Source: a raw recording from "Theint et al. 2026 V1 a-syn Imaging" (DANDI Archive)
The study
The authors inject primary visual cortex (V1) of Thy1-jRGECO1a mice with alpha-synuclein pre-formed fibrils, which seed aggregates like those in Lewy body dementia, or with a control solution. They image the awake mice through a cranial window over the following months to ask how the pathology affects spontaneous and visually evoked activity.

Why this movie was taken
It is one of many recordings, not chosen for what it shows, made 6 months after injection. The file does not say whether this mouse got fibrils or control. Upper layers of V1, awake and head-fixed. Left: jRGECO1a fluorescence, brighter when neurons and their processes fire; it does not report aggregates. Right: dF/F of the same field against each pixel's 30th percentile, 0% (black) to +64% (white); faint flickering grain is photon noise. By protocol, drifting gratings (8 directions) were shown to the opposite eye for 1 s, with 3 s of gray between; onsets and directions are not in the file. The clip is a 59.6 s excerpt, 150 frames about 0.4 s apart, each averaging 4 raw frames, so fast events are blurred. Pixels 1.1 µm. Frames were rigidly aligned; motion in depth remains and bleaching is uncorrected.

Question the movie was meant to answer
Which cells or processes in this field change brightness while gratings are shown, when, and how strongly?

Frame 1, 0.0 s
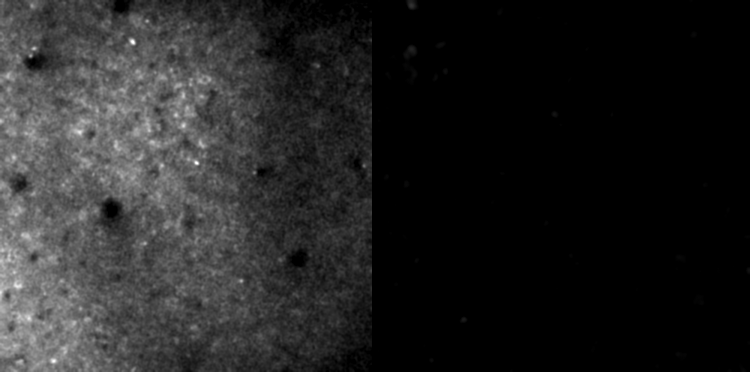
This field is upper-layer mouse V1, where excitatory neurons expressing jRGECO1a weave dendrites and axons into a dense neuropil. When a neuron spikes, voltage-gated channels admit calcium, the indicator binds it and brightens within tens of milliseconds, then fades quickly: its half-decay in V1 of Thy1-jRGECO1a lines was 110-180 ms under light anaesthesia [PMC6181368]. In healthy V1, a drifting grating drives neurons tuned to its direction, while running and arousal change response size. The recording asks which elements respond here six months after injection; seeded alpha-synuclein could alter synapses and excitability, but this mouse's treatment is unknown and aggregates are invisible.

The network is now quiet. The neuropil is about 11% dimmer than its typical level in this clip, and dF/F is almost zero throughout, a value that also hides anything below baseline. Only a few faint, cell-body-sized or smaller patches show, clustered near one corner. Few cell bodies stand out, as expected where resting somata are no brighter than the processes around them. The large, round dark gaps are probably vessels crossing the plane, and the smaller ones unlabelled cells or nuclei. Compact bright puncta that stay dark in dF/F could be indicator accumulated in lysosomes, which is common with jRGECO1a and unresponsive to calcium [PMC4846379]. The dimmer side probably reflects shading or lower expression rather than silence. One frame cannot say whether a grating is on.

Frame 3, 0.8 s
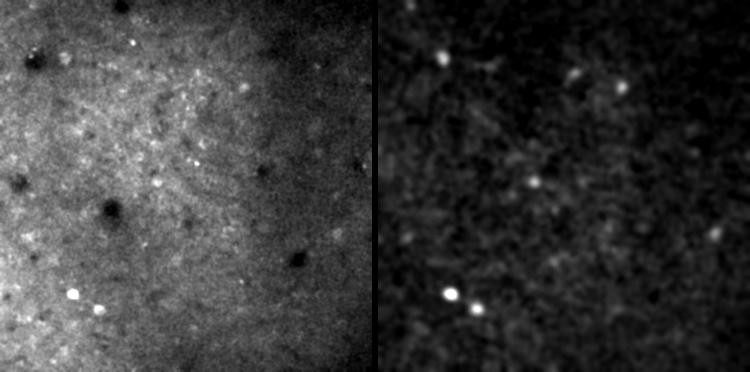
The network has left rest, and a sparse set of neurons is firing. Two neighbouring lower-corner cells lead: nearly indistinguishable from the neuropil at first, both are bright by 0.4 s, one already at the top of the dF/F scale, and at 0.8 s both are at or near it. By then about five more scattered, compact bodies have joined more weakly. Their size and roundness suggest somata, where a burst of spikes would load calcium faster than pumps clear it, and which stay hidden at rest because their fluorescence matches the neuropil.

The neuropil also rises across the field, by about 15% from its low level at 0.0 s, probably the summed activity of many axons and dendrites. The inactive puncta keep their sharpness meanwhile, so a change of focus is a poor explanation. The staggered recruitment would fit a grating driving tuned cells, or an arousal-linked or spontaneous event; one episode without stimulus times cannot decide.

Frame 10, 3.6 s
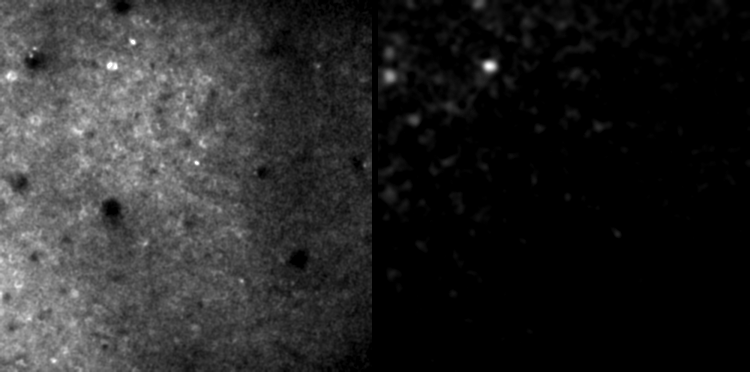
Activity has passed from one small set of neurons to another rather than simply dying away. The leading pair lost about half its signal or more within 0.4 s and was faint by 1.6 s, as expected when a brief burst stops and calcium is cleared. A third cell in the lower field flashed at 1.2 s, while a central cell faded more slowly, perhaps because it kept firing. Different cells brightened at 2.4, 2.8 and 3.2 s, and one of the last is now the strongest. Some active bodies appear ring-like, which fits cytoplasmic indicator around a dimmer nucleus and supports calling them somata.

These onsets span about 3 s, longer than one grating, so if the protocol was running, some firing fell in gray periods: spontaneous activity or offset responses. At 3.6 s the neuropil dims by about 5% within one frame and dF/F drops to baseline or below across most of the field. The inactive puncta keep about 95% of their usual contrast, so quieter input to the neuropil explains the drop better than a shift of focus.

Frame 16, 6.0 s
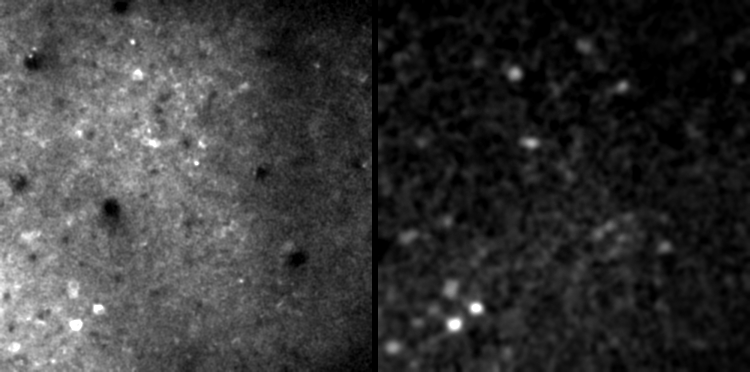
A second, stronger recruitment now builds in V1, mostly in a small lower-corner cluster that includes the pair that led at 0.8 s. First, the cell leading at 3.6 s fades by 4.0 s as one at the field's lower edge flares; that one is weak by 4.4 s and gone by 4.8 s, consistent with a short burst and fast calcium clearance. Two upper-central cells then stay moderately active through 4.8 s. In the cluster, one member of the early pair appears at 5.2 s, saturates dF/F at 5.6 s and stays bright at 6.0 s, probably from sustained firing. The other member peaks and weakens, while a third cell beside them fires at 6.0 s; shared input could explain this staggering.

The neuropil recovers unevenly, lower field first at 4.0 s and nearly everywhere by 4.4 s. The inactive puncta stay sharp, so this looks like activity returning region by region. The 4.4 s rise follows the first by about 4 s, matching the grating cycle, but the cluster starts later; one interval proves nothing.

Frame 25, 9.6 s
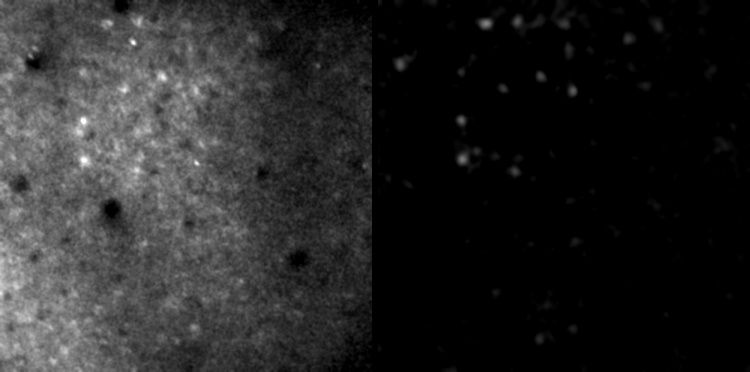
The lower-corner pair that opened the clip fires together again, so these neurons burst repeatedly within seconds. By 6.4 s the two saturated cells of the 6.0 s cluster are fading, one faster than the other, and by 7.2 s they are near baseline. At 8.0 s the original two neighbours brighten together; both saturate dF/F at 8.4 s, dim slightly by 8.8 s and are dark by 9.2 s, while the third cell of the cluster stays silent. Joint bursts at 0.8 and 8.4 s, with staggered firing at 5.6 s, suggest shared input.

The broad, weak rise at 8.0 s, across upper-field cells and neuropil, comes about 4 s after the last, strengthening the case for grating locking. But the repeating cell's peaks are only about 2.4-2.8 s apart, so at least one is probably spontaneous or an offset response.

From 9.2 s the tissue itself seems to move. Sharp, inactive puncta lose about a quarter of their contrast as the field falls below baseline, which calcium would not do to them, so a depth shift or motion blur is likely. The upper-field bodies bright at 9.2 s and still visible at 9.6 s may be firing, newly in focus, or both.

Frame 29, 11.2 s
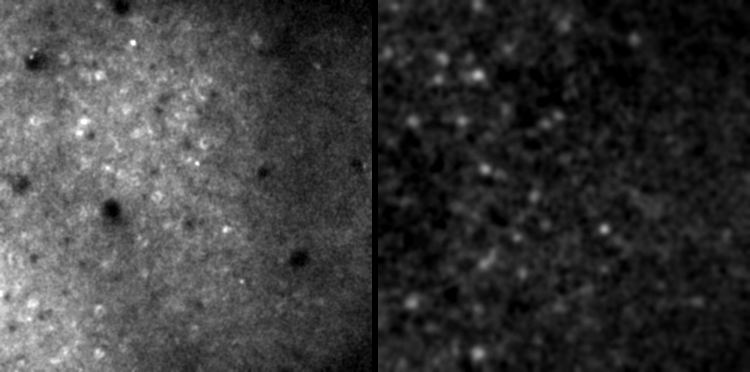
The tissue has probably moved under the microscope, so this interval says more about which cells lie in focus than about which are firing. At 10.0 s nearly the whole field is below baseline, the bodies seen at 9.6 s fade together, and the inactive puncta reach their weakest, about 30% below normal contrast. By 10.8 s their contrast is back to about 90% and neuropil dF/F recovers almost everywhere, while small ring-like somata become distinct in the raw fluorescence at new positions. Such a loss and return of fine structure fits brain motion, perhaps from running or a postural shift.

Some spiking may lie beneath it: one compact body strengthens from 10.4 to 11.2 s as others weaken or appear, but none saturates dF/F as the earlier bursting neurons did. The recovery comes about 2.8 s after the 8.0 s rise, but because it follows refocusing it cannot count for or against grating locking.

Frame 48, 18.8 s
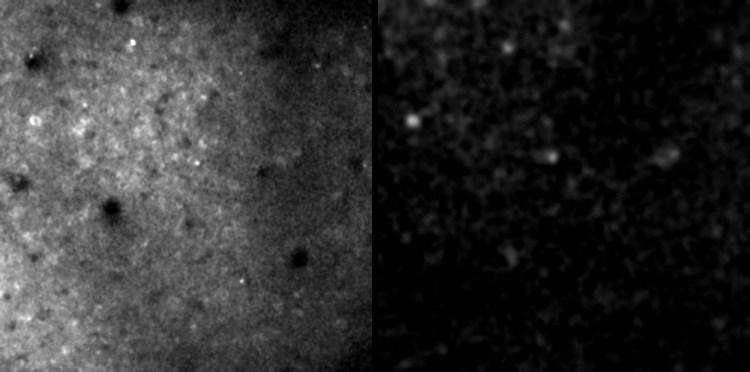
V1 reaches its strongest joint bursting so far and then turns sparse again. One upper-field neuron saturates dF/F from 12.0 s and a second joins at 12.4 s. At 12.8 s the lower-corner pair saturates with them, four bursting neurons at once, as the neuropil rises by about 6%; shared visual or arousal input could drive this, although the cells start at different times. More cells join at 13.2 s, and the leaders are fading by 13.6 s. The lower pair brightens once more at 14.0 s, followed by other cells at 14.4-14.8 s and a weaker central and lower set at 15.2 s.

The first upper-field neuron, dark by 15.2 s, bursts again at 16.0-16.4 s, while its upper-field partner is at most weak. The roughly 4 s spacing matches the grating cycle, though a cell tuned to one direction need not answer successive gratings, so spontaneous bursting remains possible.

By 17.6 s the neuropil is about 4% below its usual level with puncta sharp again, which fits quieter input. At 18.8 s a ring-like upper-field soma leads that also brightened at 11.6 and 15.6 s.

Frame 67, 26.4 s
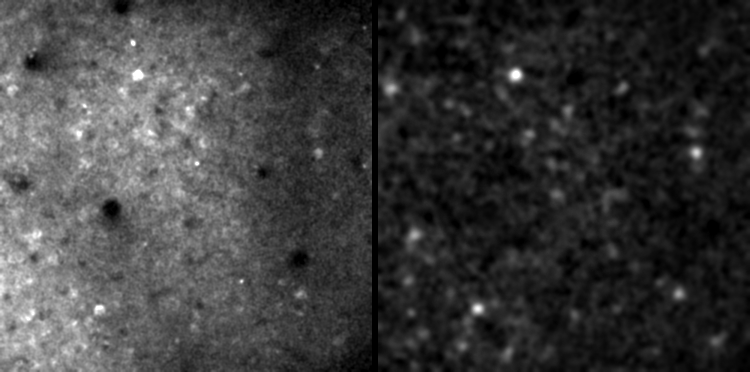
V1 falls into its deepest common quiet so far and then recruits a wider but still sparse set of neurons. At 19.6 s an upper-central neuron saturates dF/F and is mostly gone by 20.0 s. By 20.4 s the neuropil is about 15% below its usual level and no soma stands above baseline; 0.4 s later it is back to normal. The inactive puncta keep their full contrast throughout, so neither lost focus nor weaker excitation explains this. A shared drop in input to the neuropil fits better.

A broad, weak rise follows at 22.0 s, and at 23.2 s the upper-field neuron that led at 12.0 and 16.4 s bursts again. At 24.0 s the background falls by about 7%, yet one neuron brightens strongly, with a short taper that may be a proximal dendrite, and is lost by 25.2 s. A central cell is then brightest, with several ring-like somata. At 26.0 s both lower-corner neurons burst together again, and at 26.4 s the same upper-field leader saturates dF/F as neuropil rises broadly. Shared visual or arousal input could drive this, but no single 4 s rhythm runs through all of these cells.

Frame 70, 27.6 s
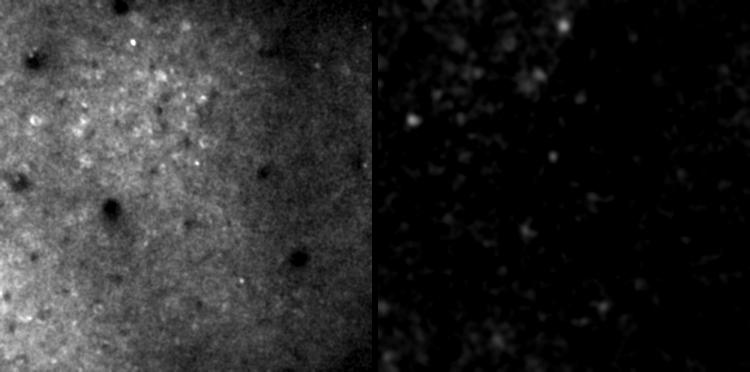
V1's widespread firing ends within about a second as bursts stop and calcium is cleared. The saturated upper-field soma falls to moderate dF/F by 26.8 s and is lost by 27.2 s. The bright far-side neuron and the strongest lower-field cell drop to roughly a third of their signal within 0.4 s. With a half-decay of 110-180 ms in Thy1-jRGECO1a V1 [PMC6181368], the end of firing alone can produce losses this fast.

Neuropil is still raised by about 6% at 26.8 s, then returns to its usual level at 27.2 s and falls about 5% below it by 27.6 s, while one upper corner stays near normal. The inactive puncta stay sharp, so this uneven fall probably reflects input leaving some regions sooner than others. A ring-like soma stays bright at 27.2 and 27.6 s, the one that led at 18.8 s, and another appears near the upper edge; both probably fire against the quieter background.

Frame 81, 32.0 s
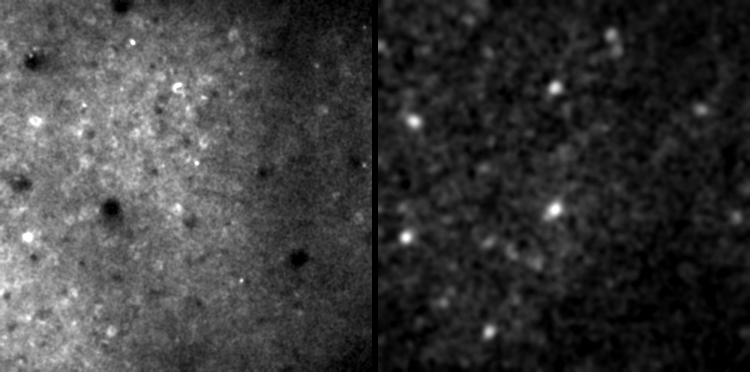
V1 now recruits a new set of neurons after another field-wide quiet, nearly as deep as that at 20.4 s. From 28.0 to 28.8 s the neuropil lies 10-12% below its usual level, least so in the lower corner, and almost no soma is active; the ring-like soma and upper-edge cell fade with it. The inactive puncta keep their contrast, so this looks like a shared loss of input rather than lost focus. The neuropil is back to normal by 29.2-29.6 s, with only a field-edge cell bright at 30.0 s.

Firing then rises quickly. By 31.2 s both cells from 27.6 s are bright again, along with others. At 32.0 s the ring-like soma persists, the upper-edge cell has largely faded, and several neurons, including a central one, have become very bright, while neuropil gains only a few percent. The ring-like soma has now brightened near 11.6, 15.6, 18.8, 27.2 and 31.2 s, intervals close to 4 s or twice that. This could reflect tuned responses to some gratings, but stimulus times are needed to tell.

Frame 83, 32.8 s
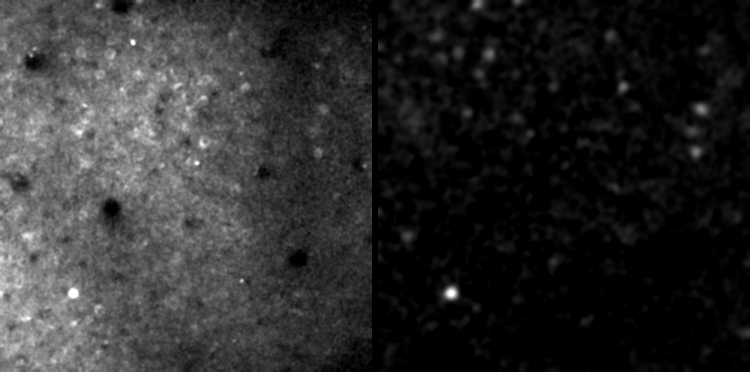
V1's wide recruitment collapses within 0.8 s, leaving one strongly active neuron. At 32.4 s the central cell has lost most of its signal, one other lower-field cell has vanished and the ring-like soma has fallen to about half. One upper-field and one lower-field neuron hold on, then nearly disappear by 32.8 s. Bursts ending at different times, each followed by fast calcium clearance, account for these staggered losses.

By 32.8 s neuropil has fallen about 7% from its 32.0 s level and is at or below baseline over much of the lower and central field, while faint ring-like somata are distinct in the upper field. The inactive puncta stay fully sharp, so quieter input explains the fall better than motion. A far-side soma seen at 32.0 s persists as neighbours appear.

One lower-field neuron, weak at 32.4 s, instead saturates dF/F at 32.8 s as tissue around it dims. It is one member of the lower-corner pair that has fired together before; here its partner stays weak. This selective rise most likely reflects a burst, and the pair's coupling is therefore not fixed.

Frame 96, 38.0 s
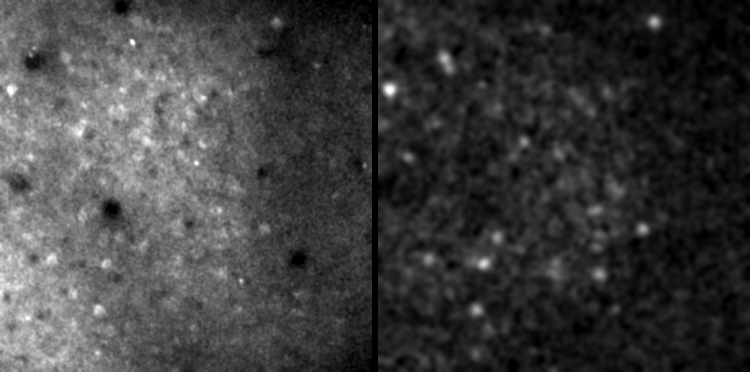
V1's somata fall almost silent, fire in a brief lower-field group, and then join in one of the larger recruitments so far. At 33.6 s the neuron saturated at 32.8 s is barely detectable; at 34.0 s it is bright again with two others in the lower field, so it probably fired a second burst. An upper-field soma brightens at 34.4 s, is lost at 34.8 s and returns at 35.2 s with several neighbours and a neuropil rise in the upper field.

The main event comes at 36.0 s. Two upper-field neurons, one upper-central and one in the lower field, reach or approach the top of the dF/F scale as about ten cells light up. By 36.4 s the upper-central and far-side lower ones remain moderately bright. At 37.2 s the lower-field cell is still active beside newly bright neurons, one below the central vessel, but it and the vessel-side cell are nearly lost by 38.0 s. A neuron at the field's edge saturates dF/F from 37.2 to 38.0 s despite a broad neuropil rise, which favours sustained firing. The neuropil rises at 35.2 and 38.0 s are only about 2.8 s apart, so not every rise fits one response per grating.

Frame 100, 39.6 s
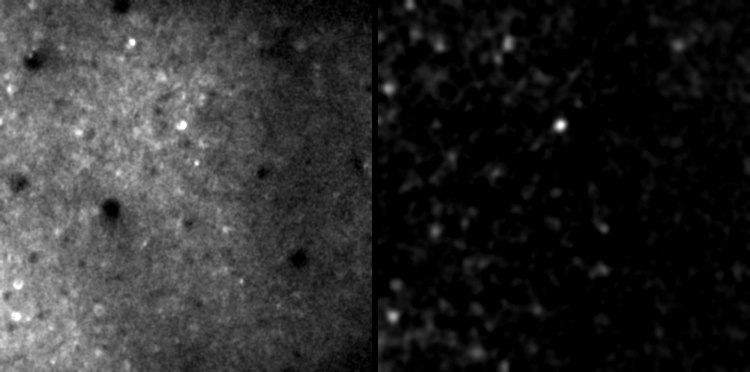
One upper-central neuron probably fires strongly while V1 around it quietens. Undetectable at 38.8 s, it appears at 39.2 s and saturates dF/F by 39.6 s, even as the neuropil falls about 10% from its raised level. A rise over two frames against falling surroundings suggests continuing spikes loading calcium. The inactive puncta are slightly weaker at 39.6 s, so a small focal shift could alter its apparent size.

Before that, a loose central group and one lower-field neuron brighten at 38.4 s, and most have faded by 38.8 s. The field-edge neuron drops at 38.4 s to little above its surroundings, is bright again at 38.8 s, then declines through 39.6 s. jRGECO1a in Thy1 mice decays fast enough, with a half-decay of 110-180 ms [PMC6181368], for a pause between two bursts to produce such a gap.

A lower-field soma, one of the lower-corner pair, keeps its place from 38.0 to 38.8 s and then fades, while another cell at the lower edge flares only at 39.2 s. The neuropil decline is slightly stronger toward the central and far side.

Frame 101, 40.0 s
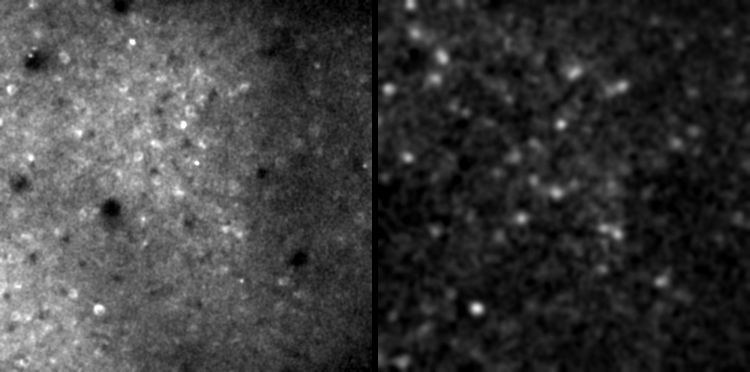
V1 passes from one dominant neuron to many moderately bright ones as the neuropil recovers. Within 0.4 s the upper-central neuron drops from saturated dF/F but remains distinct, as expected when its firing slows and calcium clears.

Meanwhile a scatter of central, upper-field and far-side bodies brightens, about eleven in all, and neuropil fluorescence rises by about 10%. A ring-like lower-field soma, barely detectable in dF/F at 39.6 s, becomes the brightest; it is a member of the lower-corner pair that has burst repeatedly, so firing is the likely cause. Two cells in the lower corner and one near the upper edge fade almost completely.

So many gains alongside a broad neuropil rise fit a shared input, visual or arousal-linked. The inactive puncta also regain the little contrast they lost at 39.6 s, so sharper focus may add to how distinct the ring-like somata look, but that change is small beside the rise in calcium signal.

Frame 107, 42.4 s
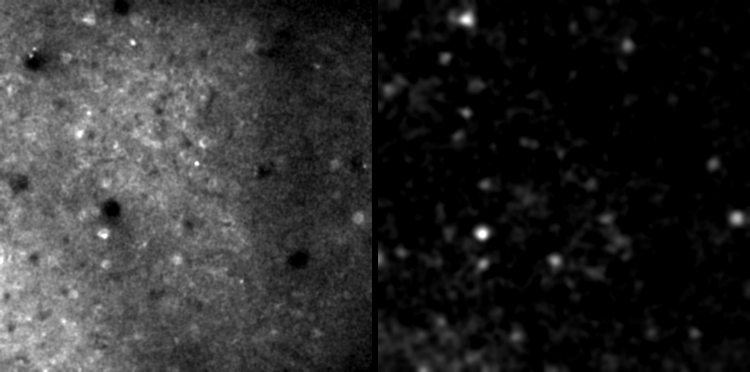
Three V1 neurons burst together, one upper-central and two toward the far side. They strengthen from 40.4-40.8 s and saturate dF/F at 41.2 s while neuropil stays near its usual level, so continued spiking loading calcium explains the climb. By 41.6 s one is almost gone and the others much dimmer; given the indicator's short half-decay in these mice, the end of the burst is enough to explain that joint fall.

The lower-field soma bright at 40.0 s falls to about half by 40.4 s and is lost by 40.8 s, the course expected of a burst ending.

Activity then passes to a vessel-side neuron and one near the upper edge, both at the top of the scale at 42.0 s. They remain bright at 42.4 s although the neuropil, raised mainly on the near side at 42.0 s, falls to baseline or below over most of the field. Their persistence through that change favours real firing, and the inactive puncta stay sharp, so the background drop is probably quieter input. A far-edge soma also stays visible from 40.8 s, weakening briefly at 41.6 s.

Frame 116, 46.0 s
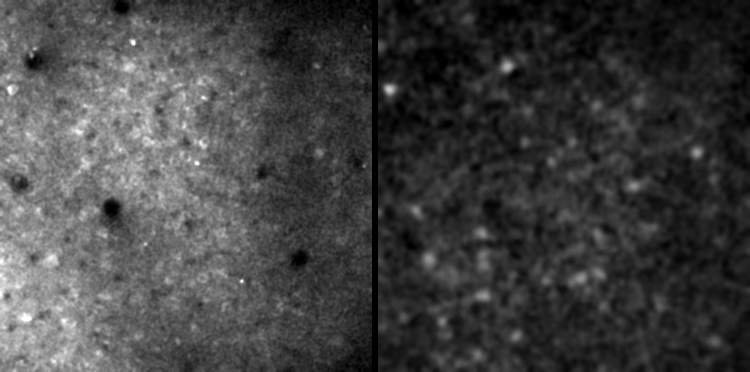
V1 drops into the deepest and most complete quiet of the clip so far and then recovers. Before the loss, the vessel-side neuron weakens at 43.2 s while adjoining bodies beside it brighten, then nearly saturates dF/F again at 43.6 s as a cell across the vessel appears; renewed spiking could reload its calcium, and about ten cells are active.

By 44.0 s these cells are almost gone. The neuropil falls about 14% within 0.4 s and reaches about 18% below its usual level at 44.4-44.8 s, with no active soma detectable. The inactive puncta keep full contrast and the fine texture is unchanged, so this is not lost focus, and constant puncta also argue against weaker excitation. Calcium therefore seems to fall together in the processes of the whole field, as it would if a shared input stopped. In other work, neuropil activity in mouse V1 was coherent over at least 200 µm [PMC5519560].

Neuropil returns patchily at 45.6 s and broadly at 46.0 s, with thin, process-like streaks and scattered, moderately bright bodies. The strongest, in the upper field and at its edge, may be firing; the vessel-side cell stays weak, so its burst has probably ended.

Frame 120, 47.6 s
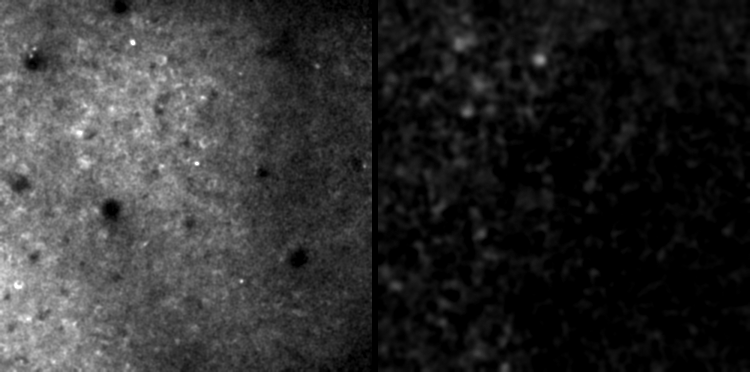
V1's recovery from the deep quiet overshoots into the strongest neuropil signal so far and then settles. At 46.4 s many bodies from 46.0 s fade while the neuropil stays about 7% above its usual level and other cells appear. At 46.8 s neuropil reaches 9% above it and many scattered somata brighten together, led by a cell against the central vessel that comes close to saturating dF/F. This could be a shared visual or arousal input, or a rebound after the silence. One lower-field body is clear at 46.0 s, faint at 46.4 s, clear again in the same place at 46.8 s and faint at 47.2 s; with fast calcium clearance, two short bursts could produce this.

The vessel-side cell falls to about a third of its signal by 47.2 s, which its calcium clearance can explain. By 47.6 s the neuropil is only about 2% below its usual level, slightly above it in the upper corner and slightly below elsewhere, so the wave has ended without another deep quiet. The inactive puncta stay sharp throughout. One ring-like upper-field soma strengthens slightly as its surroundings dim and is probably firing.

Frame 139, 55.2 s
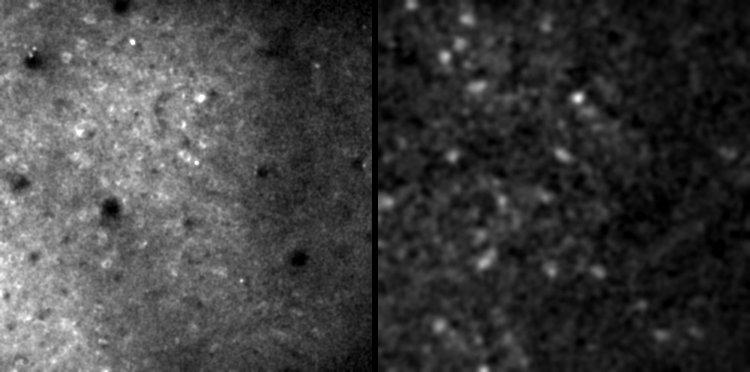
V1 falls into another near-complete quiet and then shows one of its broader recruitments in this clip. The soma from 47.6 s is gone by 48.8 s, when one lower-corner neuron stands out, bright from 48.4 to 49.2 s. At 50.4 s several cells fire, including an upper-field neuron last seen leading at 12.4-13.2 s. By 51.2 s a few weak cells and an adjoining pair below the central vessel remain.

The neuropil then sinks to about 16% below its usual level at 52.4 s, with no active somata from 52.0 to 53.2 s, and recovers first in the far lower corner. The inactive puncta stay sharp, so input rather than focus is the better explanation. The deep lows at 20.4, 28.4, 44.4 and 52.4 s lie whole multiples of about 4 s apart, as a grating cycle would predict, although most cycles have no such deep low.

Activity returns locally at 54.0 s, led by a lower-field neuron and two upper-central ones. By 55.2 s neuropil rises over most of the field with many scattered somata. The lower-field neuron persists more faintly under a new upper-central leader, and the 48.8 s neuron and part of the 51.2 s pair reappear, probably firing again. Shared visual or arousal input could drive this rise.

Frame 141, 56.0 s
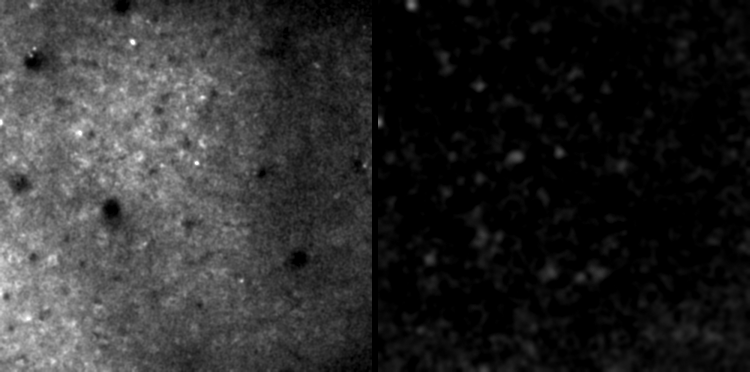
V1's broad recruitment ends over two frames as bursts stop and neuropil input falls. By 55.6 s the upper-central leader has lost most of its signal and two upper-field somata have nearly faded, while neuropil stays about 2% above its usual level in patches. Other cells decline less: an elongated upper-field body, a central one and the pair below the vessel remain visible as a few weak bodies appear nearby. Bursts ending at different times, followed by calcium clearance, would produce this unequal decay.

By 56.0 s the neuropil is about 3% below its usual level and roughly half the field sits at or below baseline, with slight signal left toward the lower edge. Ring-like somata become less distinct, but the inactive puncta keep their contrast, so their cytoplasmic calcium has probably fallen rather than the cells leaving focus. One upper-corner soma persists throughout, so it may still be firing; a weak central body that emerges only now may be starting to.

